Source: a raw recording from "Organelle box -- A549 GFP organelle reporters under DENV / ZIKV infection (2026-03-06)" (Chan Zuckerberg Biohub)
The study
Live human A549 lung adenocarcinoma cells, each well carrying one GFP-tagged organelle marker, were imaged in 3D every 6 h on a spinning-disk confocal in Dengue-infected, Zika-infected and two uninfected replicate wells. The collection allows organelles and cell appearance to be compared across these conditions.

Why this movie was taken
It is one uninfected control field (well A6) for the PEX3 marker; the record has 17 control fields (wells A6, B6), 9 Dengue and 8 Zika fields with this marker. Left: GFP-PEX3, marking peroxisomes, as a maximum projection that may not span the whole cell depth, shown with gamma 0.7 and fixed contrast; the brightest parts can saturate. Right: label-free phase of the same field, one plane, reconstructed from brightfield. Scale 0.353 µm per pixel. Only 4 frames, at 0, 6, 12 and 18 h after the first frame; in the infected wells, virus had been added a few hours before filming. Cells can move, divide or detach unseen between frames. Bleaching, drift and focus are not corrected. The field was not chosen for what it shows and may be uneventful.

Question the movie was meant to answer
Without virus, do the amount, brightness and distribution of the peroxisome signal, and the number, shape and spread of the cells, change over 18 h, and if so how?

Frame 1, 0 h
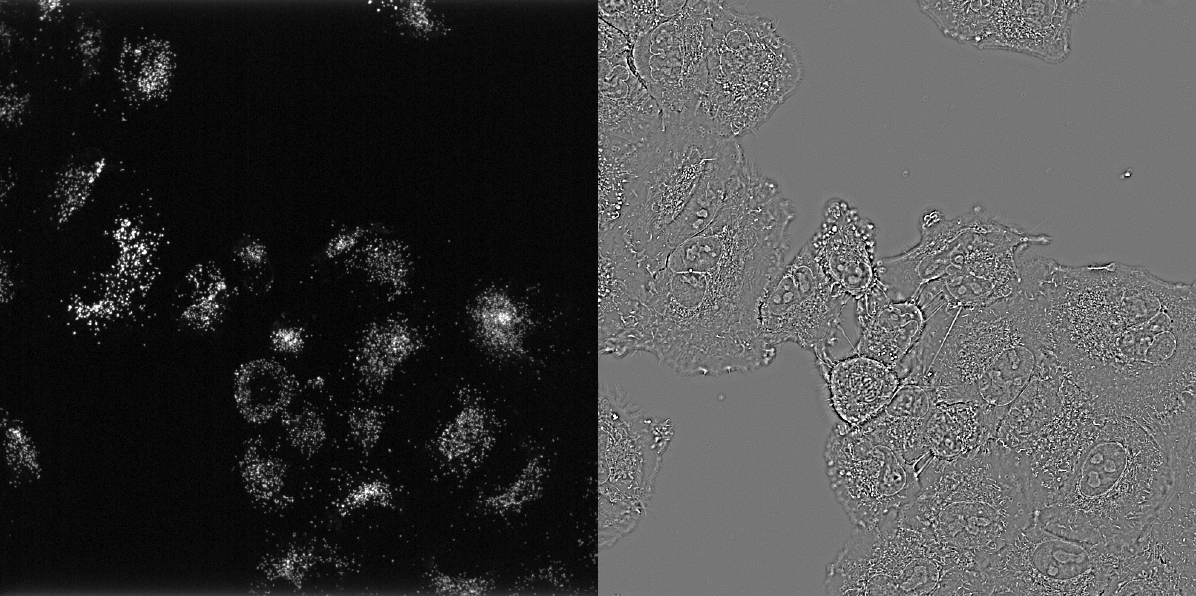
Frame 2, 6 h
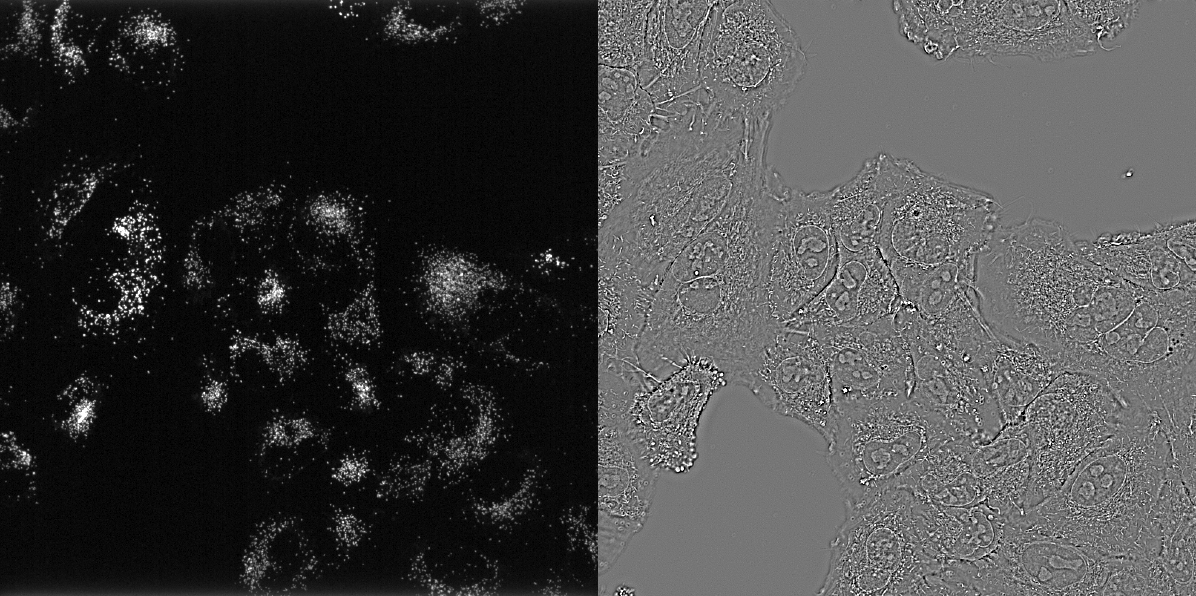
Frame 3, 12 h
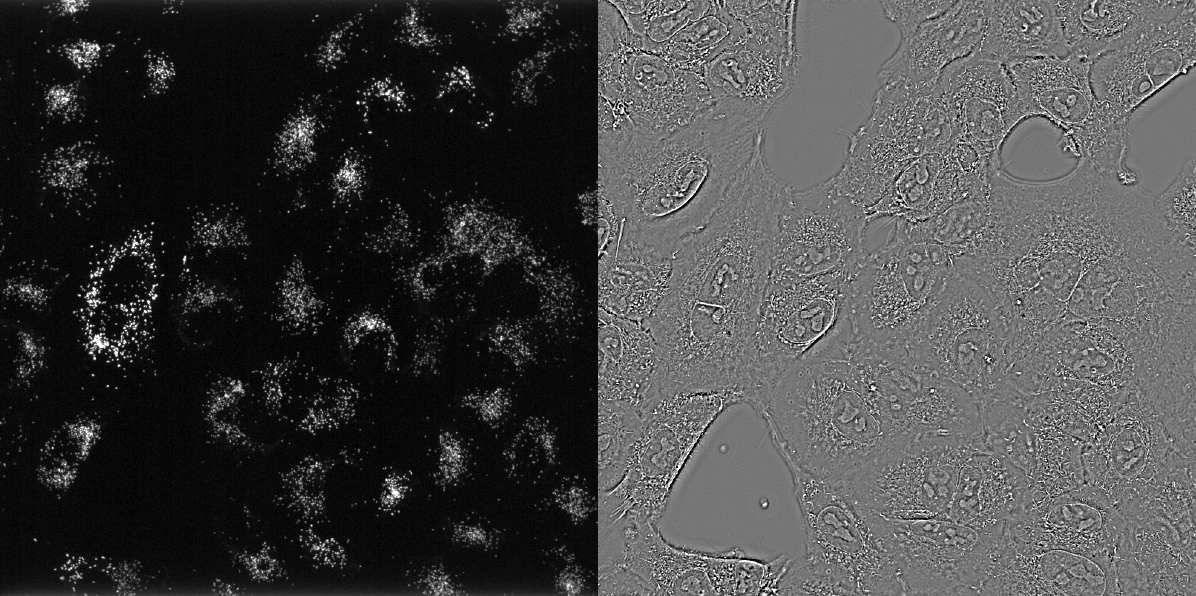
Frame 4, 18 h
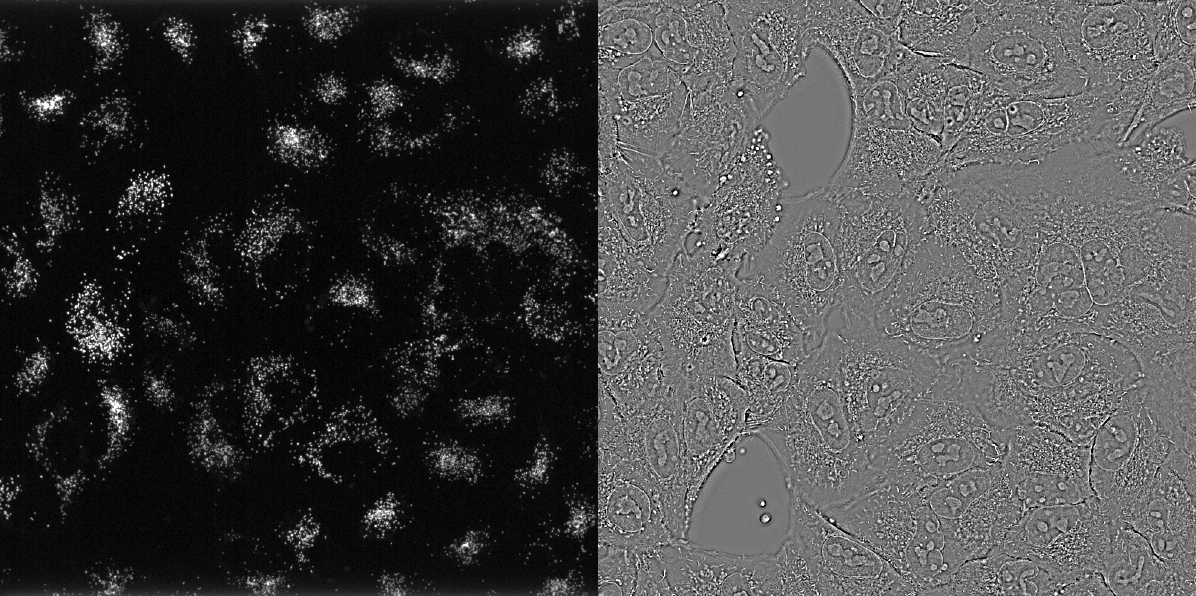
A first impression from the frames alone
Unusually bright peroxisomes persist in one cell, then appear as two unequal groups with about the same combined signal. Frames: from 0 to 12 h one apparently binucleate cell holds puncta nearly twice as bright as elsewhere but not measurably wider. They change from a crescent to a ring around both nuclei. At 18 h two bright groups lie in separate, apparently mononucleate cells, split roughly 30:70, with combined signal near that of the 12 h ring. Known: daughters inherit existing peroxisomes, and GFP-PEX3 level can vary between cells. Inference: the bright puncta act as a natural lineage tag, and inheritance may have been unequal with little new synthesis. If the cell truly had two nuclei, separation into two mononucleate cells would be unusual; two closely apposed cells, or late abscission after an earlier mitosis, are alternatives.

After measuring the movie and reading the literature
Bright-peroxisome binucleate cell probably divided into two unequal daughters
In one example, a lung cancer cell that seems to have two nuclei and has unusually bright peroxisomes was replaced between 12 and 18 h by two cells apparently joined by a thin bridge, one with about two thirds of the visible peroxisome signal and the other about one third; the division itself was not filmed.

This is one cell and one event. The division was not filmed, no nuclear or membrane channel was available, and no ordinary sister pair could be traced for comparison; those limits come first.

One broad cell in the left island has puncta two to two and a half times as bright as elsewhere at 0, 6 and 12 h, depending on detector, but not wider. Its neighbour is ordinary in the same frame, so display and bleaching do not explain it. Bright cells occur in four of five other movies: brightness is cell-to-cell variation.

The cell appears binucleate. Two nuclei press along a flat bright line for at least 12 h and share a crescent, then a ring, of peroxisomes. No border was seen beyond the nuclei. Another cell here and one in field 2_5 look alike. One phase plane cannot exclude a membrane.

At 18 h the cell is replaced by two groups with spot amplitudes indistinguishable from the ring (KS p = 0.23, 0.20); 0 of 59 other windows in that frame are as bright. Between them is a phase-bright, spindle-shaped bridge with bright puncta, unmentioned by the first reader. This looks like recently divided sisters (inference). Signal is carried over: 280 units at 12 h, 313 at 18 h; 226 puncta, then 237. Against this, 2 of 46 other windows at 12 h were equally bright, but about 80-105 µm away.

The projected share is about 1:2: 32-34% for the upper group over four thresholds, stable to outline size, and 36:64 by fine counting. A coarse count gave 44:56. Sharpness of isolated spots is equal in both groups, so focus is not obviously to blame, but a maximum projection that misses part of the more compact upper cell, or clipping and crowding, could still produce the inequality. It is suggested, not shown. The projection is unlikely to produce the two groups or the bridge, which is seen in phase. 'Little new synthesis' is not supported: the total rose about 37%, with early values clipped.

Two-way division of binucleate cells is documented, nearest in lung-derived cells (PMC5355243; also PMC11287020). Peroxisome sharing has been reported as ordered and equal (PMC2633614) and as unequal in some mammary divisions (PMC12033372). The record has no paper. What remains is a single example of known behaviours together, where bright peroxisomes serve as a lineage tag across a 6 h gap; cause and mechanism are untested.

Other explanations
1. Two closely apposed mononucleate sisters at 0-12 h that moved apart. For: the flat bright line could be a membrane; untestable in one phase plane. Against: one crescent, then one shared ring; no border beyond the nuclei; a bridge at 18 h would need very late abscission. About 18%.
2. One bright group migrated in. For: 6 h gaps; field edge about 60 µm away; 2 of 46 other windows at 12 h were as bright. Against: those were about 230-300 px (80-105 µm) away; the nearest neighbour was dim (24.8); totals add up; the bridge carries bright puncta. About 8%.
3. Uneven or tripolar division with a large or binucleate lower daughter. For: the 1:2 share; lower nucleus looks larger, roughly 16 x 20 against 12 x 11 µm by eye. Against: poor outlines, one plane, only two bright groups. About 10-15%, as a variant of the main explanation.
4. Display, drift or bleaching artefact for the brightness. Against: field median steady and dim neighbours in the same frames. Under 2%.
5. The inequality comes from projection depth, focus or crowding. For: the upper cell looks more compact; coarse count 44:56. Against: isolated spots are equally sharp in both groups (median 0.54 and 0.52) and outline size does not matter; neither excludes peroxisomes lying outside the projection. About 50% for the ratio only.

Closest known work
Nearest: PMC5355243 (opened, passages): live imaging of binucleate human bronchial epithelial and mesothelial cells shows bipolar and multipolar divisions, with nondisjunction in bipolar ones. Same: fate of binucleate cells, lung-derived. Differs: asbestos or cytochalasin B, no peroxisomes.
PMC11287020 (opened, passages): binucleate cells made by blocking cytokinesis divide in a bipolar or multipolar way depending on cell line. Differs: induced; a search for A549 found nothing; no peroxisomes in the passages read.
PMC2633614 (opened, passages): peroxisomes cluster at spindle poles in mammalian mitosis, said to ensure equal numbers; it notes that the common view was stochastic distribution. Differs: equal share, not binucleate.
PMC12033372 (opened, passages): total peroxisome content unequally shared in a subset of mouse mammary epithelial divisions; old peroxisomes selectively inherited by stem daughters. Differs: stem cells, age labels.
PMC2975642 (not opened, abstract only): background.
Left as new: one uninfected A549 example in which bright GFP-PEX3 marks both products of an apparently binucleate cell, with an apparent 1:2 share. I found no paper joining binucleate division with peroxisome share.

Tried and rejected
The coarse detector gave 70:90 puncta, probably because crowding hid puncta in the lower cell; a finer one gave 86:151. Both are reported. No sister pair in the overlays could be followed safely across 6 h, so there is no split-ratio control. An automatic search for other phase-bright bridges found none but also missed the known one, so it counts for nothing. Nuclear areas were judged by eye and support no claim. The bright cells at 18 h in movie 1_8 could not be traced to an origin.

